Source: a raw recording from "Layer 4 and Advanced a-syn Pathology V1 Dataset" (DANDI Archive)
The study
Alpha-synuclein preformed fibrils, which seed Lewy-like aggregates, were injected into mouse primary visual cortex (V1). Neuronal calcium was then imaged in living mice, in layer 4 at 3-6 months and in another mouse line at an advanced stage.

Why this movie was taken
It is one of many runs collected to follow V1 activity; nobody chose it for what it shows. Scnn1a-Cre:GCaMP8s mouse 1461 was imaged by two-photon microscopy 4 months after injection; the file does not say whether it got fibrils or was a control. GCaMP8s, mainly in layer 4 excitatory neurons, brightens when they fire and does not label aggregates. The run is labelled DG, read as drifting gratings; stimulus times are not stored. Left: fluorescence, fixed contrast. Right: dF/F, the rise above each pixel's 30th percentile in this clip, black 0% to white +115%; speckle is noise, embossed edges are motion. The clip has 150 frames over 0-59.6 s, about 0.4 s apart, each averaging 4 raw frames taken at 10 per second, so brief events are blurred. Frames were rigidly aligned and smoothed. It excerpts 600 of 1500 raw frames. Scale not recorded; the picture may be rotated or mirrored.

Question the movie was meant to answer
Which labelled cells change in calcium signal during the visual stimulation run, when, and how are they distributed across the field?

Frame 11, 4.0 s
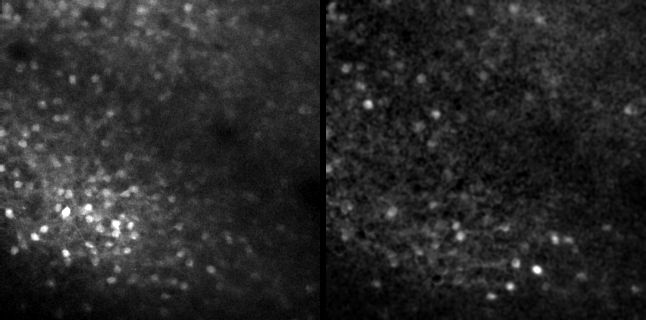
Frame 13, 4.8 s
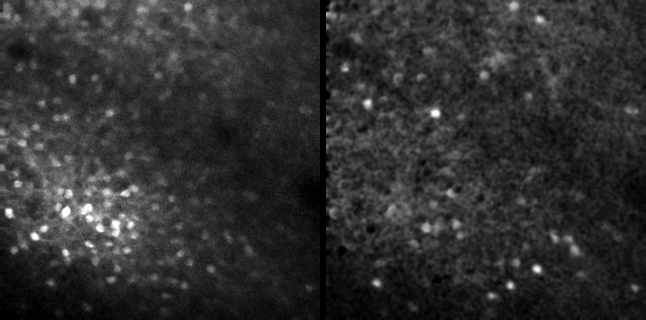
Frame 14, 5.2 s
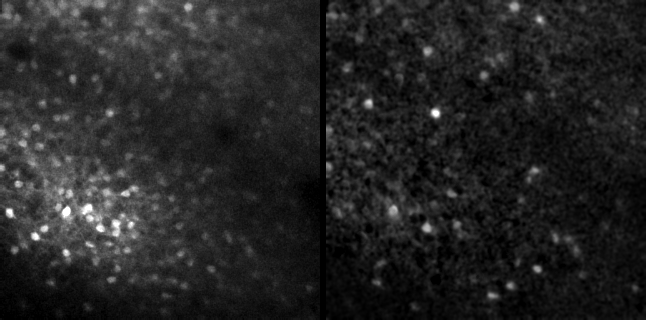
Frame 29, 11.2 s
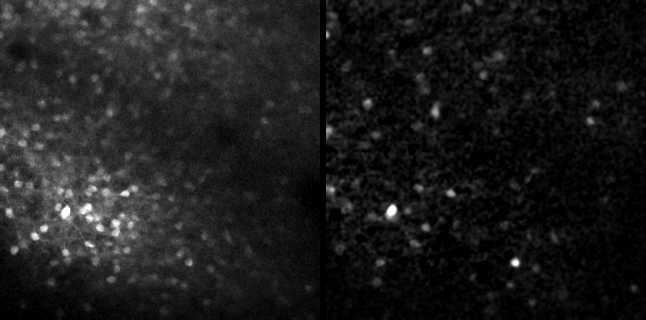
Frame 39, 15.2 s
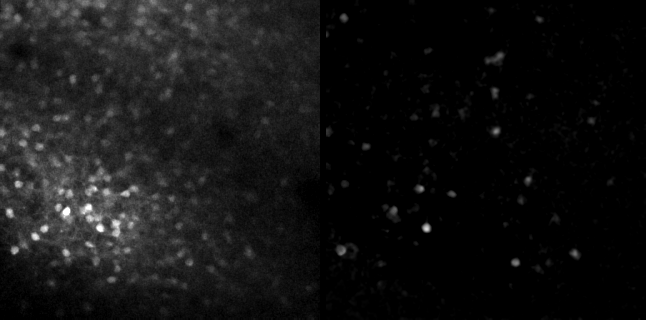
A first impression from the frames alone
Field-wide brightness steps could include an additive offset, such as stimulus-screen light reaching the detector. Seen: the background jumps or collapses within single 0.4 s steps while the pattern of somata hardly changes. In several rises the proportional change is larger where tissue is dim (notes: about 6% in the patch against 9% elsewhere near 4.8 s, and 6% against 15% at 24.0-25.2 s). Inference: an equal number of added counts everywhere would give this, so screen light is a rival to neuropil calcium that the notes never tested. It would also fit larger swings in grating runs than in the spontaneous run. Against it, some falls are proportionally even (about 17% and 20% everywhere), and some haze is regional. Both sources may be mixed, and any neuropil or stimulus-rhythm claim depends on separating them.

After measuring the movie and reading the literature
Brightness steps scale with labelling; not screen light
The whole picture of mouse visual cortex does brighten and dim in steps within 0.4 seconds, but the change is about the same percentage in dim and bright tissue, which rules out screen light as the main source and points to ordinary calcium activity in the diffuse background of nerve-cell processes.

Not testable here: laser-off frames, stimulus times, axial position and raw 10 Hz frames. What can be decided is whether the added counts are flat, as screen light would be, or follow the labelled tissue.

The steps are seen. The diffuse background behind layer 4 cells varies by 6.8% over dark, with 37 changes above 5% within 0.4 s, unrelated to lateral motion.

They are not flat. In 37 of 37 such steps, and 233 of 239 across six movies, a change proportional to local fluorescence fits better than a constant; 6 of 239 have an additive share above one half, all in two grating runs. For the whole main movie the share is -0.016 (CI -0.052 to 0.020), with zero change at 163 counts against an estimated dark level of 161. Synthetic additive and half-additive movies return 0.97 and 0.48. All 29 automatically found dark spots in the six movies move less than their surround. If the dark level were as high as the display floor, the share would be 0.18 here and at most 0.46 elsewhere, so a minor admixture survives.

The reader's cue, larger percentages in dim tissue, vanishes at 4.8 s over dark (14.7% vs 14.4%) and stays modest at 24-25.2 s (10.2% vs 12.9%). Tile fits for 61->64 give share 0.01, though 61->63 alone gives 0.32.

A flickering laser would also be proportional. Quiet bright somata speak against it: 156 of 247 follow the surround rather than their own brightness, against 6 of 218 in gain simulations. But 91 of 247 do not, over all somata only 337 of 694 do, and fine contrast moves at 0.39-0.68 of the background. Co-active cells explain this (inference); a minority gain term is not excluded.

Neuropil and out-of-focus calcium is therefore the best explanation, at about 75%. Its tie to the gratings is untested. A 4 s rhythm appears in 4 of 5 grating runs and not in the one spontaneous run, but this movie is the exception (p=0.08). Swings are about twice as large in grating runs as in that mouse's spontaneous run, where depth and power may differ.

Averaging blurs onsets and clipping hides the darkest pixels, but neither would make a flat offset proportional in unclipped tiles. The nearest paper opened, PMC5519560, describes field-wide grating-driven neuropil in mouse V1 with lumen signal near 0.6 of neuropil; PMC6971207 reports presumptive layer 4 neuropil responses. Only a quality check of these six runs is new, and it says nothing about fibrils.

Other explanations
1. Additive screen light as the main source: <2%. For: patch percentage is lower at 61->64; 6 of 239 steps have share above 0.5. Against: 233 of 239 steps, controls, and all 29 automatically found dark spots in six movies move less than their surround (slopes 0.44-0.79). The dark level was estimated: if it were as high as the display floor (180) the share here would be 0.18; the extreme in any movie is 0.46, so a minor admixture is not excluded (about 10%). A true dark level below the estimate would make addition less likely still.
2. Global gain (laser, detector, blood absorption) as the main source: about 12%. For: proportionality, intermediate fine-structure values, mixed result over all somata. Against: quiet-soma test with controls; larger swings in grating than in spontaneous runs of one mouse (depth and laser power may differ).
3. Axial motion/focus as the main source: about 8%. For: embossed edges; normalised sharpness falls as background rises (r=-0.74), as haze also predicts. Against: no lateral link; fine contrast rises with brightness. Axial position untested.
4. Display/processing: clipping at 180 counts hides the darkest pixels; averaging four frames blurs step onset. Neither can turn a flat offset into a proportional one in unclipped tiles, as the conversion restores raw counts and >1% clipped pixels were masked (inference). Skipping dark subtraction changes percentages strongly (7.9% vs 4.6% at 9-10 -> 12-13).

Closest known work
PMC5519560 (passages read), the nearest: grating-driven neuropil in mouse V1, coherent across the field, decaying slowly with distance, with vessel-lumen to neuropil signal ratio typically 0.6. Same: field-wide diffuse signal, lumens that follow at a reduced rate. Differs: layer 2/3, OGB/GCaMP6s, known stimulus times, no fibrils.
PMC6971207 (passages read): Scnn1a-Cre layer 4 V1, presumptive neuropil responses to phase-reversing gratings. Same cell class; differs: one-photon endoscopy, GCaMP6f, familiarity design.
PMC8643497 (search result only, not opened): cortical function after striatal alpha-synuclein seeding.
Searches on stray light returned nothing relevant. Left as new: only the quality check that these six runs are not dominated by screen light.

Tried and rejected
Additive regression with positive controls and per step with dark-level sensitivity: rejects dominant addition. Quiet-soma test with gain controls in six movies: disfavours dominant gain, but not cell by cell. Row profiles over eight steps: no clear edge, uncalibrated and blurred by averaging, so not used as evidence. Rhythm in the main movie: inconclusive. Cannot be run: raw 10 Hz frames, laser-off recording, stimulus alignment, axial position.

